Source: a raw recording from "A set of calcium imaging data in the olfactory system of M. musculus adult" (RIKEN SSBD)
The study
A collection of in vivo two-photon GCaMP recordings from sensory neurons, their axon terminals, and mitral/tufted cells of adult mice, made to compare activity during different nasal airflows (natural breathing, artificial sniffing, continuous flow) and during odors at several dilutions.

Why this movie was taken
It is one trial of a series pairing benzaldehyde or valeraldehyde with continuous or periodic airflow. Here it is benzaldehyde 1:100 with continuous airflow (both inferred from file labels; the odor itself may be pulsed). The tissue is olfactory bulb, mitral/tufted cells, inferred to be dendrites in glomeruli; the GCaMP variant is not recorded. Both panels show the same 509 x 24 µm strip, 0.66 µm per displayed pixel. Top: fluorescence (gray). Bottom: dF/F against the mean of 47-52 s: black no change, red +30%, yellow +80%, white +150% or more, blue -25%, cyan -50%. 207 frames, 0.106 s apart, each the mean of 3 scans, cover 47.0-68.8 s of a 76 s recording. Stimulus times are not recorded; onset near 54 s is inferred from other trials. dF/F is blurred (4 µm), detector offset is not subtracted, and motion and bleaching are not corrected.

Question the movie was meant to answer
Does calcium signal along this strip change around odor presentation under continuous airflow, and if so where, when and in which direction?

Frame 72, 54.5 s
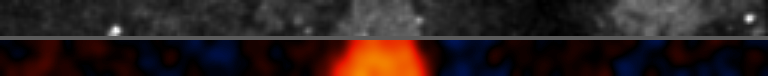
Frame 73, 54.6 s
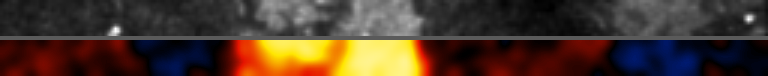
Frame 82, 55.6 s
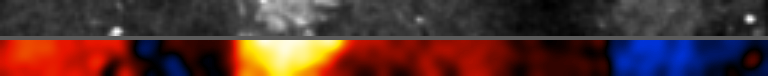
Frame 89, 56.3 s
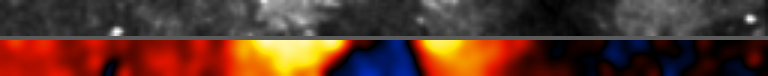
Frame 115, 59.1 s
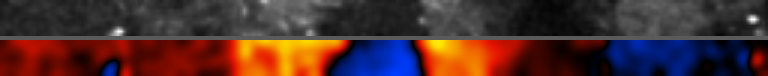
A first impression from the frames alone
The fastest responder is excited for about 1 s, then locked below rest to the end of the clip. Seen: the tufts rise at 54.5 s, peak near +110% at 54.6 s, cross below rest by 56.3 s and settle near -28%. They show no 0.6 s pulsing, no rebound when pulsing stops near 60.4 s and no recovery by 68.8 s. Known: strong odor can drive sensory neurons with a well-matched receptor into adaptation or depolarisation block. Inference: the earliest glomerulus may carry the highest-affinity input, so 1:100 benzaldehyde silences its sensory neurons, including their airflow-driven firing. The notes report that sniff-locked swings in this glomerulus also vanish in periodic trials. Long-lasting GABA inhibition of the tufts or terminals remains possible. If block by lingering odor is correct, the glomerulus might fire again as odor clears.

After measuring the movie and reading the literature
Strong odor silences one early-responding glomerulus
In a mouse given strong benzaldehyde, one of the first glomeruli to answer is excited for about one and a half seconds and then falls to a low, steady level, losing even its normal response to puffs of airflow, and it had not recovered when the clip ended.

The cause is untested: no sensory-axon, glutamate, dilution or drug data exist in this set. What follows concerns one glomerulus, D, in one strip.

Each olfactory glomerulus collects input from one receptor type. When benzaldehyde 1:100 arrives, D's calcium rises at 54.5 s, peaks at 54.6 s, crosses rest at 56.0 s and stays low until the clip ends at 68.8 s. The reader was right about this, but D is first alone in only 1 of 4 benzaldehyde movies and ties with a neighbour in 3. The drop recurs in 4 of 4 benzaldehyde movies and 0 of 2 valeraldehyde movies. A trace of 0.6 s pulsing remains, about 1.5% of baseline, against 16-34% in neighbours.

Imaging faults do not explain it. Movie 104 drifts 2.3 um, but 106 hardly moves and shows the same drop. Nothing is clipped, and late texture matches between the four movies. Scan averaging and blur cannot empty one glomerulus for 12 s.

The periodic-airflow movies are the most telling. D first swings with every artificial sniff by about 40% of its mean; after odor the swings fall to under 1% of that in 2 of 2. B, C and G keep 61-85%. E, which stays excited, keeps only about 25%, so the loss is strongest in D rather than unique to it. D ends at one level in all four movies, whatever its resting level. That suggests a calcium floor, but the short valeraldehyde undershoot nearly reaches it too, so the floor alone cannot tell lost input from inhibition.

Duration helps. After valeraldehyde of similar peak effect, D recovers in about 5 s, and during it follows every pulse. After benzaldehyde it stays down more than 12 s. I infer, at about 60%, that benzaldehyde blocks spike output of D's sensory neurons while odor lingers. Odor-specific GABA inhibition, about 22%, is the main rival.

The kind is known. Conway and colleagues (PMC11633753) saw brief excitation then a fall below baseline in the most sensitive glomerulus, in sensory terminals too and despite GABA-B and D2 block, with a late rebound. No rebound appears here by 68.8 s; the remaining 7 s of recording was unavailable. What I did not find in print is the loss of airflow-locked activity in such a glomerulus. The likely source, Iwata et al. 2017, was not openly available and may plot these trials in Fig. 8 or S8. Odor timing is inferred from signals.

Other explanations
1. Long-lasting, odor-specific GABA inhibition of the tufts: about 22%. For: D's valeraldehyde undershoot reaches nearly the same floor; C and E stay active and could drive it; PMC11908152 explains falling responses in sensitive glomeruli by bulb inhibition. Against: that undershoot lasts only about 5 s, and the fall is confined to D.
2. Transduction adaptation (including cross-adaptation of the airflow response) without spike block: about 11%. Against: Conway argue adaptation alone would not take activity below baseline.
3. Presynaptic GABA-B/D2 suppression: about 5%. Against: Conway's drug test, in another odor and glomerulus.
4. Delayed receptor antagonism: about 1.5%. Against: strong initial excitation.
5. Focus, drift or bleaching: below 1%.

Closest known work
PMC11633753 (Conway et al. 2024, passages opened): nearest. Same: the most sensitive glomerulus to a strong odor peaks briefly, falls below baseline in M/T dendrites and sensory terminals, with a delayed rebound, attributed by a model to depolarisation block. Different: ethyl tiglate and hexyl acetate; loss of airflow-locked activity is not described in the passages read. Left as new: that loss, in one glomerulus, 2 of 2 movies.
PMC7198493 (passages opened): OMP-null sensory neurons are silenced by depolarisation under odor, cAMP or mechanical puffs, in vitro; controls are not.
PMC11908152 (passages opened): sensitive M/T glomeruli respond less at high concentration, benzaldehyde among the odors; explained by bulb inhibition.
PMC8059884 (passages opened): M/T suppression tracks reduced glutamate.
PMC13116878 (passages opened): basal glomerular activity depends on sensory spiking and airflow.
Lecoq et al. 2009 (cited): searched, not found open, not read.

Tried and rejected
'Fastest responder': narrowed, since D is first alone in 1 of 4 and tied in 3 of 4. Drift or focus: same drop in 106 with almost no drift, same late texture across movies. Display clipping: late D has no zero pixels. Single burst plus indicator decay: the fall is about twice as slow as valeraldehyde offset; not decisive. Common floor as proof of lost input: weakened, because the valeraldehyde undershoot nearly reaches it. Neighbours released when D falls: E reaches half height 0, 0, 0.95 and 0.74 s after D crosses baseline; too variable, not claimed.

